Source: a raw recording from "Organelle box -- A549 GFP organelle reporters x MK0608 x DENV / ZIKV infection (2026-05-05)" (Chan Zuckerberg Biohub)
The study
Live A549 human lung adenocarcinoma cells carry one GFP organelle marker and one mCherry virus reporter. Wells combine MK-0608, an inhibitor of viral genome replication, or DMSO vehicle with no infection or dengue or Zika virus.

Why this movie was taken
It is one of several fields of an uninfected well with 30 µM MK-0608, to compare with uninfected DMSO (G2) and Zika-infected DMSO (G4) wells. Top left: GFP-G3BP1, a stress granule marker (maximum projection, possibly not the cells' whole depth). Top right: label-free phase, one plane. Bottom left: mCherry pAL17, a Zika translocation sensor; from general knowledge, such sensors are anchored in the endoplasmic reticulum and enter the nucleus once cut by viral protease. Bottom right: merge, GFP green, mCherry magenta. Four frames, at 0, 6, 12 and 18 h after the first; 0.353 µm per pixel. Time of drug addition is not given. Cells can move, divide or detach unseen between frames. Fluorescence has gamma 0.7 and fixed contrast, and bright parts can saturate; bleaching, drift and focus are uncorrected. Fields may overlap.

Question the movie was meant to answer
In uninfected cells given MK-0608, do the distribution and brightness of G3BP1 and the Zika sensor, and the cells' shape and number, change or stay the same over 18 h?

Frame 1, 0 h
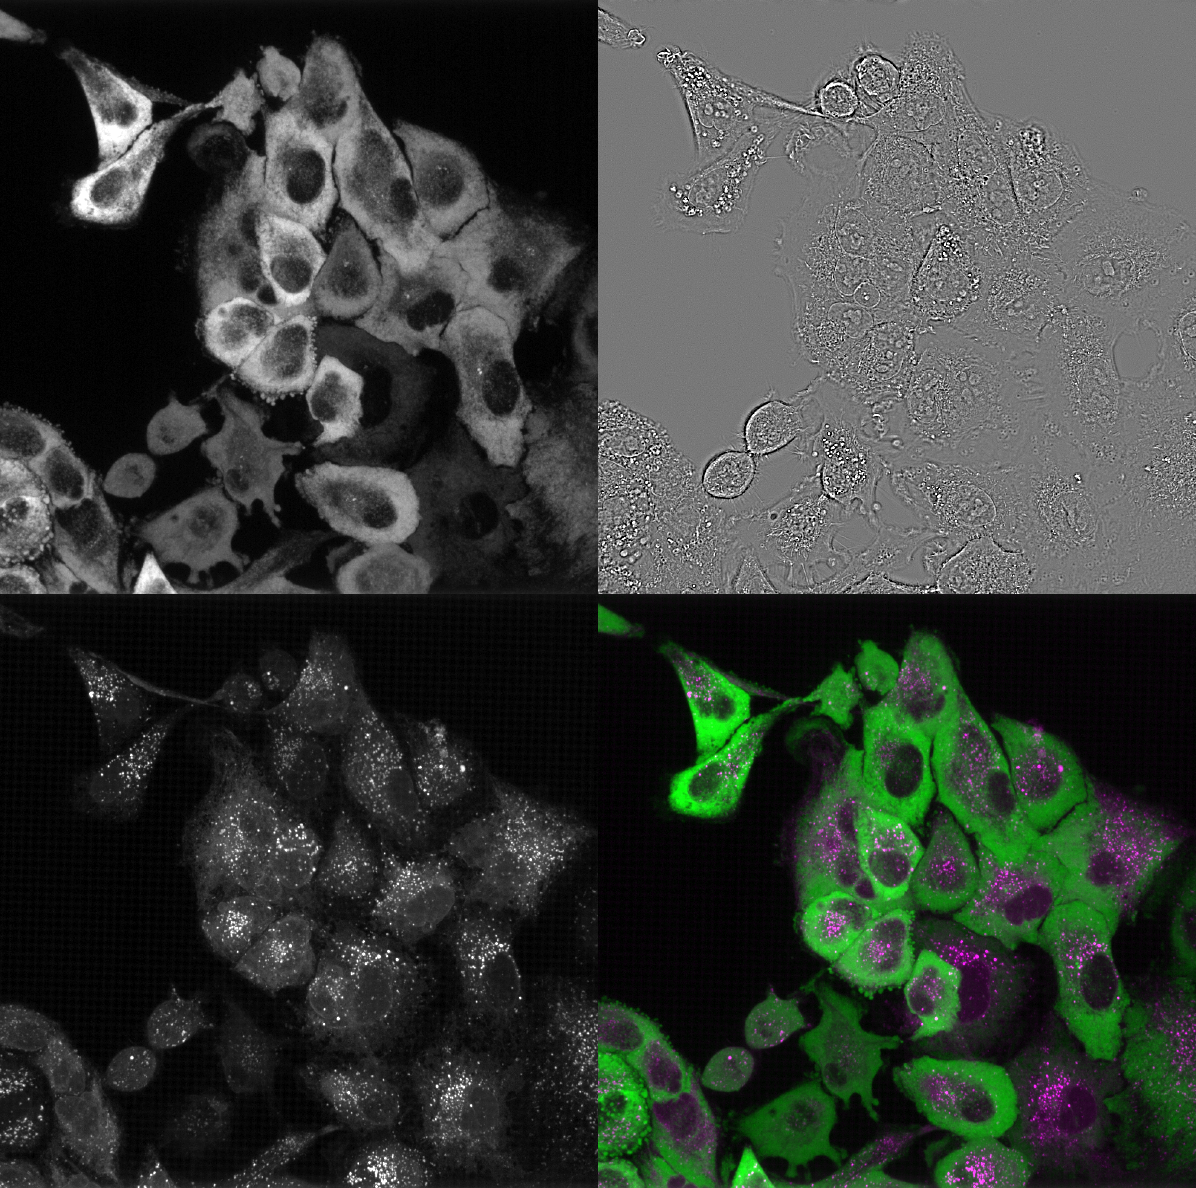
These A549 lung epithelial cells carry two reporters for events that infection could trigger. G3BP1 is an RNA-binding protein that normally stays dispersed in the cytosol; when stress stalls translation and releases mRNA from ribosomes, it condenses with that RNA into stress granules. The Zika sensor should stay tethered at the endoplasmic reticulum until viral protease frees it to enter the nucleus. MK-0608 is a nucleoside analogue known to block the flavivirus RNA polymerase [PMC4862633], so with no virus here, the movie asks whether the drug alone disturbs the cells or either reporter.

At this first time point, which may not precede drug addition, most cells look unstressed by the G3BP1 measure: it fills the cytoplasm and is largely excluded from nuclei, with only a few tiny foci in some cells. Its level differs severalfold between neighbours, probably through uneven transgene expression. The sensor forms a dim haze plus many bright, often juxtanuclear puncta, perhaps lysosomes, where mCherry is known to keep fluorescing [PMC3931630]. Away from the puncta, many nuclei carry about as much faint signal as the cytoplasm beside them. Uninfected vehicle cells in a companion well do too, so this is a baseline, possibly overlying ER or some untethered sensor. The cells form a spread epithelial island with open space beside it. A few nuclei are already notched, and one cell appears to hold several. Two touching pairs of rounded cells may be recent daughters, while a few granular or spiky cells hint at some baseline ill health.

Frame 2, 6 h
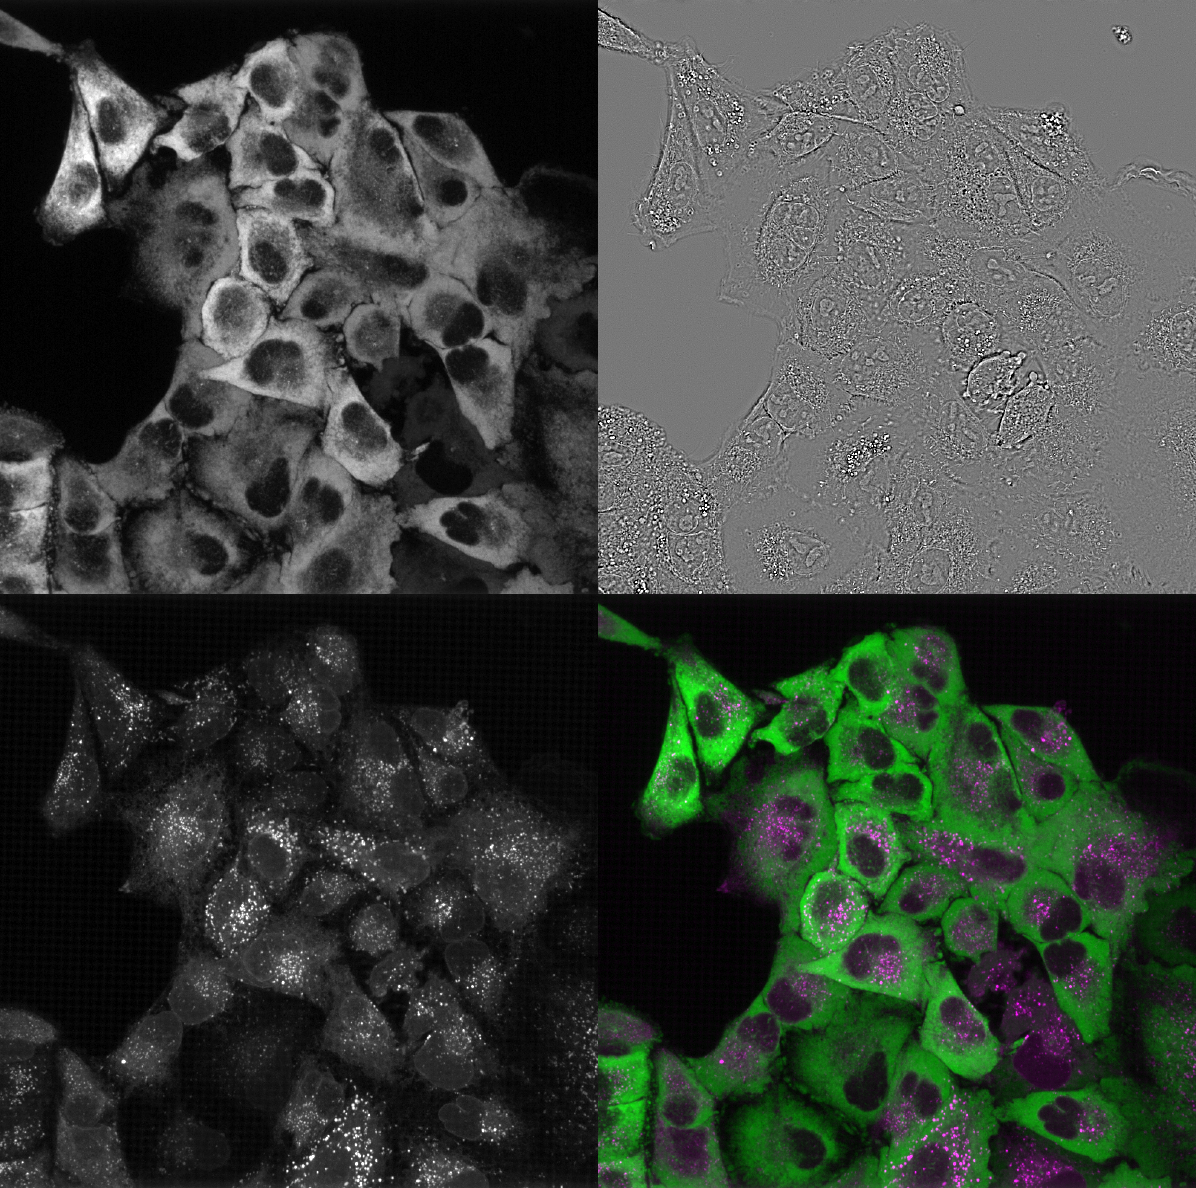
The cells are spreading and closing gaps, with no sign that 6 h in this well triggers stress granules. Flat cells now bridge the space where the rounded pair and spiky cells lay, and the rounded cells at the island's upper edge have apparently flattened too. One flattened cell still carries the dense granules of a spiky cell, and two side-by-side cells lie near where the rounded pair was. This fits daughters re-adhering after mitosis and weakens my earlier hint of ill health, although migration or unseen replacement is possible. Cell cover has risen from about 56% to 68% of the field. At two places along the upper edge, one cell has given way to two adjoining cells with similar reporter levels, so divisions probably occurred. The drug has evidently not stopped spreading, and probably not growth.

G3BP1 stays diffuse with only tiny foci. Nuclei stand out darker, probably because thinner cells put less cytoplasm above and below them. More nuclei are now visibly notched or lobed, perhaps from flattening or imperfect division. Uninfected vehicle cells in a companion well have lobed nuclei about as often, so the drug need not be involved.

The sensor remains in puncta and a faint haze with perinuclear rims consistent with nuclear-envelope ER, and shows no clear rise in nuclei. Two adjoining refractile, ruffled cells with little G3BP1 lie where a large, flat G3BP1-poor cell was at 0 h, which suggests new daughters more than unhealthy cells.

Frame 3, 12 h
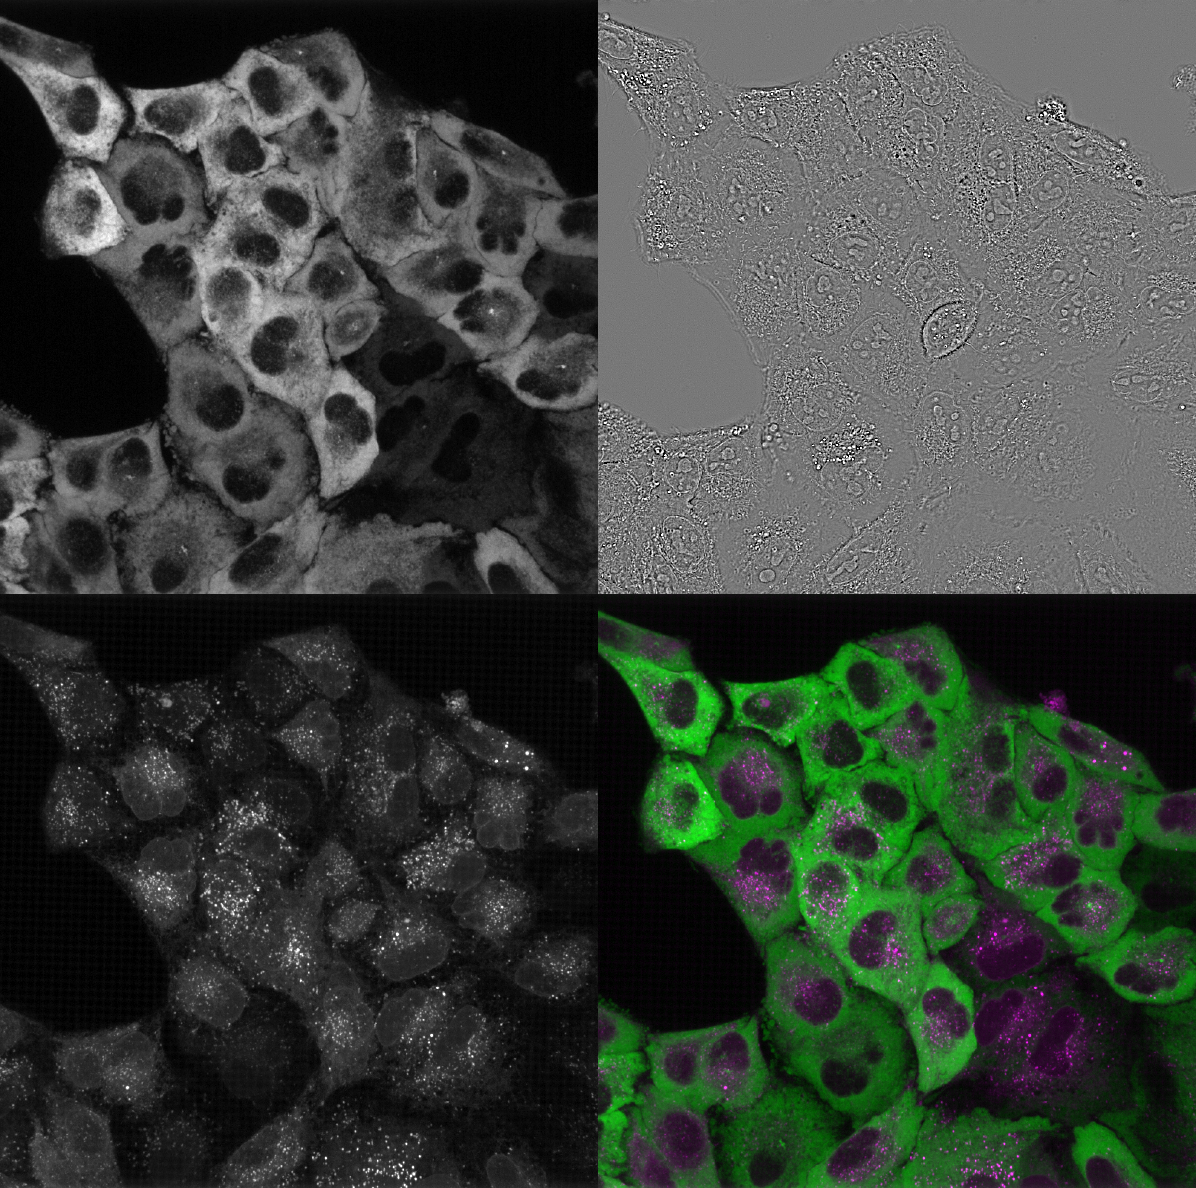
The two ruffled, G3BP1-poor cells seen at 6 h have probably spread out and joined their neighbour: three flat cells with similarly low G3BP1 now occupy that place. This favours daughters re-adhering after division over dying cells, although the division itself was not seen. A second division probably occurred at the gap edge. One large cell with two nuclear bodies at 6 h has given way to two neighbours with matching reporters, their nuclei facing each other and sensor puncta at the far sides, a mirror arrangement typical of new daughters. The small, still refractile cell remains less spread. The island stays cohesive, with no obvious cell loss.

The share of lobed nuclei is much as at 6 h, but several are now deeply scalloped, including both presumed daughters of that two-nucleus cell, where mitotic error is plausible. In some nuclei the concavity faces a juxtanuclear zone containing sensor puncta, so forces around the centrosome may be indenting them; altered lamina is another possibility. Vehicle cells show equally scalloped nuclei, so MK-0608 is not needed to produce them.

G3BP1 remains diffuse. A few cells hold one bright focus, often beside the nucleus, unlike the many scattered granules typical of stalled translation; vehicle cells have such foci too. The sensor puncta are finer and dimmer, as they also become in vehicle, so bleaching or reporter turnover is likelier than a drug effect. Faint haze in nuclei stays near its starting level relative to cytoplasm, with no clear translocation.

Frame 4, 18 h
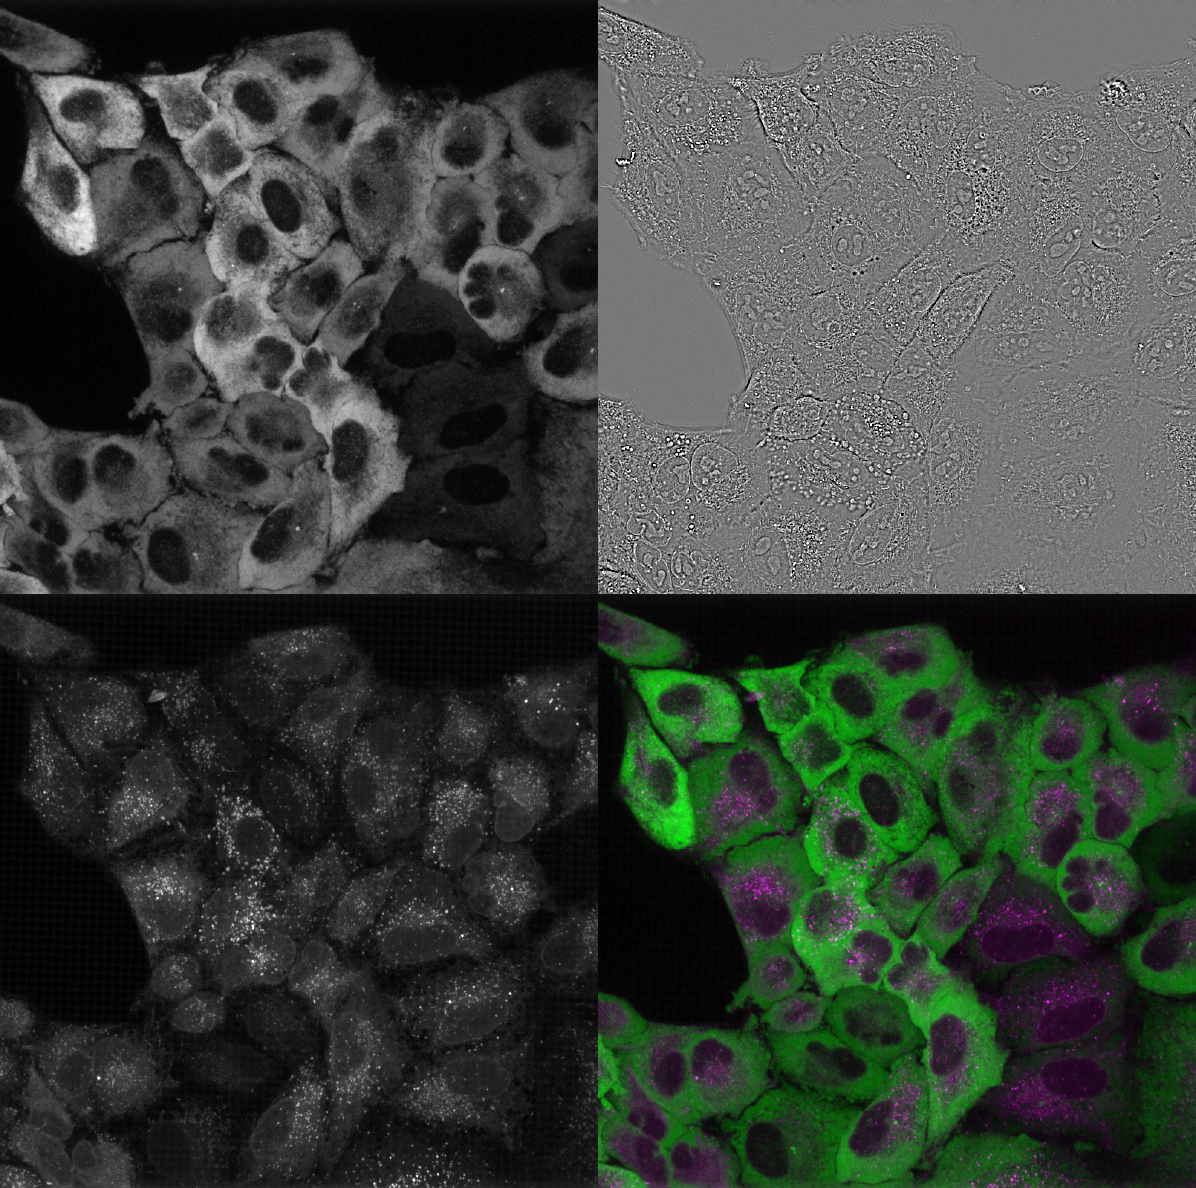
This part of the island probably gained cells by division. Beside the open gap, two larger cells have given way to four smaller ones: two with the brighter sensor, and two with the dim sensor and the same droplet-like granules as the earlier dim-sensor cell. These matched pairs suggest both parents divided between frames, though migration remains possible. A clear border now separates the two presumed daughters at the gap edge. The small refractile cell has elongated and flattened among its neighbours.

Nuclear lobing appears reversible in some cells. The three G3BP1-poor cells, whose nuclei were indented or bilobed at 12 h, now have smoother, more oval nuclei, one still with a slight waist, favouring changing mechanical forces over permanent mitotic error in these cells. Other nuclei remain deeply scalloped, so the overall share of lobed nuclei has not fallen. One of them still cups a bright G3BP1 focus, as in the apparently same cell at 12 h; that cell's outline has become compact, but it stays flat and is not visibly entering mitosis. Vehicle nuclei are lobed about as often, giving no sign of a drug contribution.

G3BP1 stays diffuse with only isolated, often juxtanuclear foci, and the sensor shows no clear rise in nuclei. Over 18 h, neither reporter gives an infection-like response. In a Zika-infected companion well, by contrast, many cells at this time hold scattered bright G3BP1 granules and sensor-filled nuclei. The cells here remain motile and apparently proliferative.

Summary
These A549 cells use G3BP1 to report translational stress and an ER-tethered sensor to report Zika protease. With no virus present, both reporters should stay in the cytoplasm unless the drug itself disturbs them. At 0 h, G3BP1 was diffuse with a few tiny foci, and the sensor formed puncta, probably partly lysosomal, and a faint haze that included nuclei. Some cells were rounded or spiky. By 6 h, flat cells had filled that space, single cells had given way to pairs at the upper edge, and two ruffled, G3BP1-poor cells had appeared. By 12 h, three flat G3BP1-poor cells occupied their place, consistent with spreading after division, and a two-nucleus cell had probably divided into two cells with scalloped nuclei. By 18 h, four smaller cells lay where two larger ones had been, in matched pairs that suggest division. The nuclei of the G3BP1-poor cells were smoother again, while others remained scalloped. Throughout, the island kept spreading and stayed cohesive, with neither widespread stress granules nor clear nuclear entry of the sensor. No division was caught directly.

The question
Distribution stayed essentially the same in all four frames: G3BP1 remained diffuse with isolated foci, and nuclear sensor haze stayed close to that of nearby cytoplasm, as in uninfected vehicle cells. A Zika-infected field shows that both reporters can respond, with many G3BP1 granules and sensor-filled nuclei by 12 h. Typical G3BP1 brightness fell about 9% over 18 h, no more than in most vehicle fields. Sensor puncta became finer and roughly half as bright, but did so in vehicle too, so bleaching or reporter turnover is likelier than the drug; the haze did not dim. Shape did change: cells flattened and cover rose from about 56% to 72% of the field, while vehicle cover also rose. Lobed nuclei became more common after 0 h and then stayed so, reaching a share no higher than in vehicle. Cell number apparently rose, mainly by 6 h, although migration contributes. So no effect specific to MK-0608 is evident here, but one well per condition and an unknown drug-addition time cannot exclude a small one.

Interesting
Nuclei become lobed and, in some cells, recover. Some concavities at 12 h face juxtanuclear sensor puncta or a G3BP1 focus, so centrosomal or cytoskeletal forces may indent them, while scalloping in the presumed daughters of a two-nucleus cell could reflect mitotic error. Lobing is equally common in vehicle, so it looks like a trait of these cells or this culture; its cause is not clear. Frequent imaging with DNA, lamin and microtubule markers would separate force from mitotic error.

Some cells hold a single bright G3BP1 focus, often beside the nucleus, and vehicle cells do too. It could be a small granule, an aggregate or centrosome-associated protein. I am moderately sure the foci are real and unsure what they are. Staining for pericentrin, poly(A) RNA and other granule proteins, plus cycloheximide, would test this.

A granule-rich, dim-sensor cell apparently persists from 0 to 12 h, and two similar cells are present at 18 h. The granules may be lipid droplets or lamellar bodies passed to daughters. Lineage is likely but unproven. Lipid dyes, ABCA3 staining and faster tracking would test both ideas.

